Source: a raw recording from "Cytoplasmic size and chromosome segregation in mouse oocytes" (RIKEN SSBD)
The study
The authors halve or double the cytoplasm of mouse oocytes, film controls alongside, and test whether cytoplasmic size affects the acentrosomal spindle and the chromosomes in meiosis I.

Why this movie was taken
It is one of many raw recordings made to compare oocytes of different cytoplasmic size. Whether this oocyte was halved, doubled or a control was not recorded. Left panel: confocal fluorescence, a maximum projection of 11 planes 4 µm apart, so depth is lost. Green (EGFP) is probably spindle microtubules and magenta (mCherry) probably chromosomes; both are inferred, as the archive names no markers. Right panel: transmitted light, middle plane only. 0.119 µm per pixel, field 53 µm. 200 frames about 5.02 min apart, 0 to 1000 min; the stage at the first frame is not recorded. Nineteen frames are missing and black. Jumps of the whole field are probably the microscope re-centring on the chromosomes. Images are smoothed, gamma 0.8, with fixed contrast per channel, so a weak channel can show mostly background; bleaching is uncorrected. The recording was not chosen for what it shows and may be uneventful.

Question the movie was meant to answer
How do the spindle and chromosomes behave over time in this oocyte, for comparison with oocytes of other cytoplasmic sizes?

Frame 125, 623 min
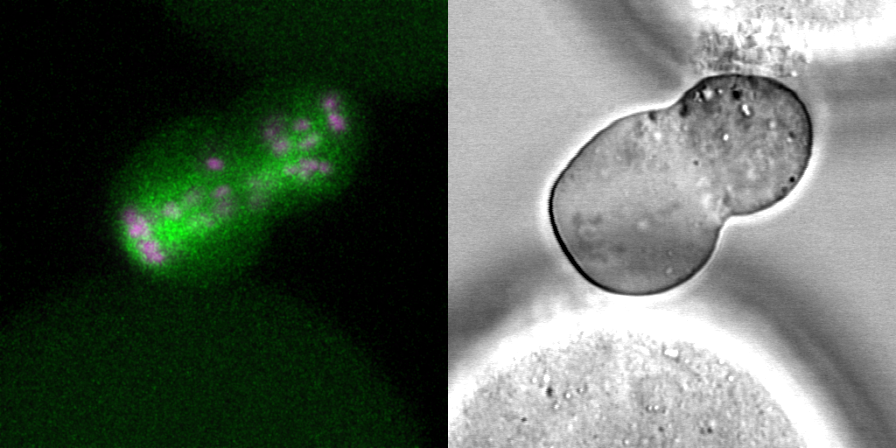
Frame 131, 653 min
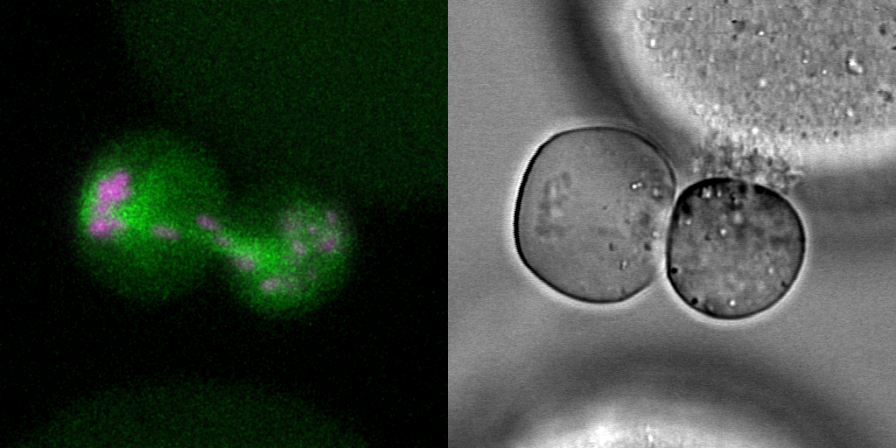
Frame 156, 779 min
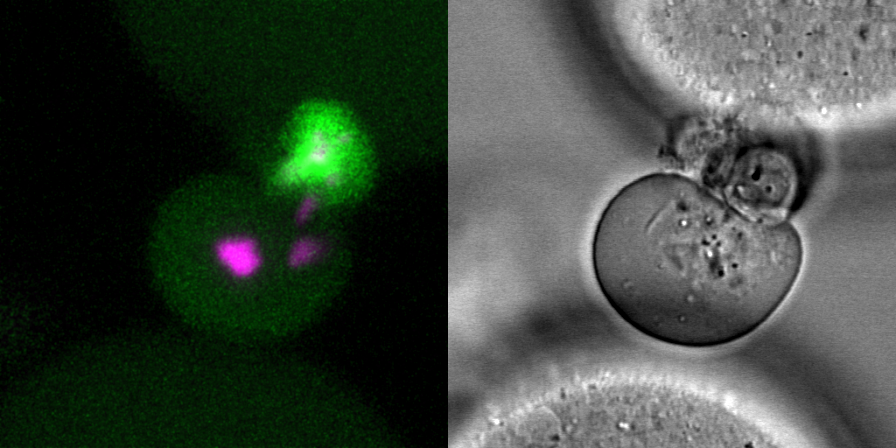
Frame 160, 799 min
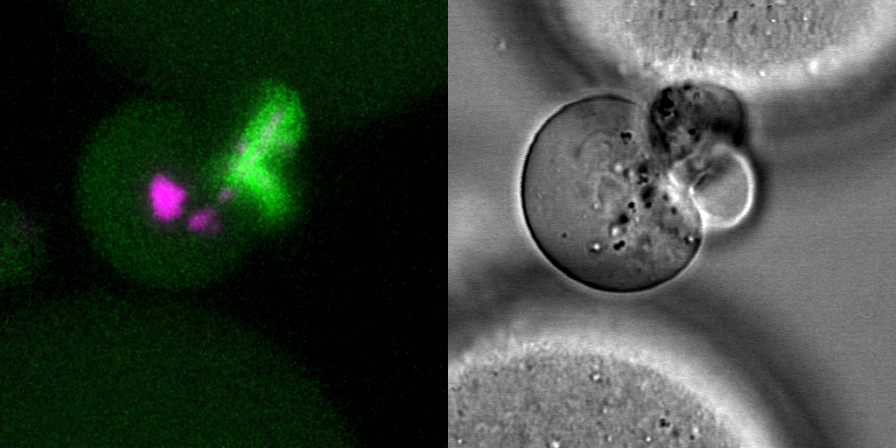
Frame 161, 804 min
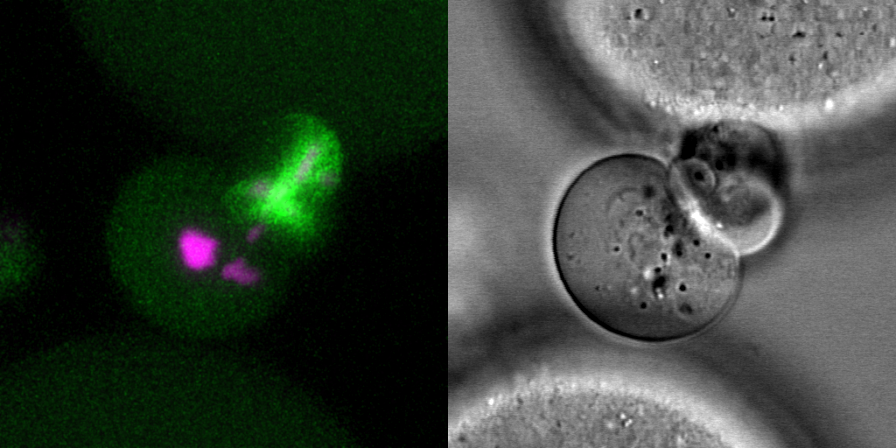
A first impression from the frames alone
Two opposite cell-cycle states side by side in incompletely separated compartments. Seen: from 683 to 739 min one compartment compacts its chromosomes into one bright mass and loses its microtubules, while the other keeps a dense array with scattered chromosomes. Chromosomes and a microtubule strand had spanned the bridge at 653 min, and the strand was still faintly visible at 714 min. Established: cytoplasmic CDK1 state usually spreads and synchronises in shared cytoplasm. Inference: the narrow bridge, plugged by chromatin, may limit mixing enough for two states to coexist, or unattached chromosomes in one half may keep a local checkpoint signal.

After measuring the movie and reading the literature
Two cell-cycle states in one half-divided polar body
In one mouse polar body that was splitting in two, one half lost its spindle fibres and clumped its chromosomes for about two hours while the other half kept a dense spindle-like array, and later the quiet half regrew fibres, but whether the halves stayed connected in between could not be shown.

First, what is missing. Calling these two cell-cycle states in one joined cytoplasm needs a CDK1 reporter in each half and a measure of diffusion through the neck. Neither exists in this file. A link test run on the pixels came out against a visible link for most of the period.

What is seen. In 1 of 3 cleaving polar bodies, that of a neighbouring oocyte, chromosomes move apart and the cell cleaves from about 608 min. At 653 min chromosomes and microtubules span the neck. The halves then diverge. In the left, green round the chromatin falls from 0.39 to 0.10 between 653 and 734 min and the chromosomes form one compact mass; in the right, the array brightens from 0.48 to 0.98 by 774 min. The oocyte reference is flat, so bleaching and gain do not explain it, and the maximum projection over 40 µm should not lose one half to focus. The first reader's observation is confirmed.

Were they joined? A strand crosses the neck until 719 min, when the left is almost empty of microtubules. At 724-794 min the weakest point between halves is 0.75-0.99 of left cytoplasm, so no link is detected. An open neck without microtubules would be missed, and projection overlap limits the test both ways.

Later events. At 744-774 min one lobe with one chromosome group joins the left half and the green round it falls from 0.29 to 0.09. This fits cytoplasm setting state, but the chromosomes may only have left the array. From 849 min the left regrows microtubules, first on the side facing the right, and the halves are level by about 900-915 min.

Explanations. Local exit with a restricting neck, about 45%; sealed sisters that partly re-fuse, about 38%; tubulin redistribution, 10%; damage, 5%; artefact, 2%. The cause is untested, and the local checkpoint idea cannot be tested here.

Elsewhere. In 1 of 3 other movies a cleaving polar body exits in both groups with a lag of about 10-25 min, or about 60-70 by a measure that includes the midzone, so some lag may be common. The other two show no cleaving polar body in the frames sampled. A second lobed polar body in the main movie is cut by the field edge and unclear.

Literature. The nearest paper opened, PMC6602339, treats sharing of checkpoint and exit signals between nuclei. The source paper was not available beyond its abstract. What is left as new is one long, reversible difference in one polar body.

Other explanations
1. Sealed compartments from about 720 min, two ordinary asynchronous sister cells, re-fusing in part at 744-774 and about 849-900 min: about 38%. For: a check (0.75-0.99 at 724-794 min), narrow neck, sharp contrast. Against: the left was already declining with the strand present; a lobe still moved across.
2. Tubulin or probe redistribution without a cell-cycle change: about 10%. For: partly reciprocal curves, equalisation; the lobe's chromosomes may simply have left the array. Against: left falls mostly before right rises; chromatin compacts; diffuse green remains about 0.10.
3. Damage or pyknosis of the left half: about 5%. Against: smooth outline, regrowth after 849 min.
4. Focus, bleaching, projection or display: about 2%. Opposite trends in the same frames and a flat oocyte reference exclude it for the difference itself. Projection can make the halves, the neck and the oocyte overlap, so it could fake or hide the link and affects the lobe reading.

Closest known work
Nearest opened: PMC6602339. Yeast binucleate zygotes keep checkpoint effectors within each nucleus, while a dominant exit signal acts on both; it also reports that both spindles in fused mammalian cells enter anaphase together. Same: whether two chromosome sets in joined cytoplasm share state. Left as new: in one polar body, a two-hour difference after cleavage began and its later reversal, provided the halves stayed connected, which is unproved.
PMC7755385 (passages): waves of tubulin change in Xenopus extract at about 30-50 µm/min; here a difference lasts about 2 h over about 20 µm, so a barrier or closure is needed.
PMC5636809 (passages): cdk1-cyclin B gradient in starfish oocytes, over minutes, no compartments.
PMC5415015: tried, not available, known only through PMC6602339.
Polar body searches listed no paper on cleaving mouse first polar bodies; ten searches of an open subset do not show there is none.

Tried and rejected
Bleaching or gain: rejected by the oocyte reference. 'Synchronous' exit in 1_31_L11: narrowed after a check to a lag of about 10-25 min. Near/far ratio before about 660 min: far ring can include pixels outside the cell; not used. Tracker of brightest chromatin: can pick the wrong mass before frame 131 and at frames 191, 196; not used. Circle fits of the left half scatter from 7.6 to 12.6 µm, so transfer of volume is suggested, not measured. Right volume: not measurable, it overlaps the oocyte. Intensity conservation: not tested, a maximum projection does not conserve intensity.

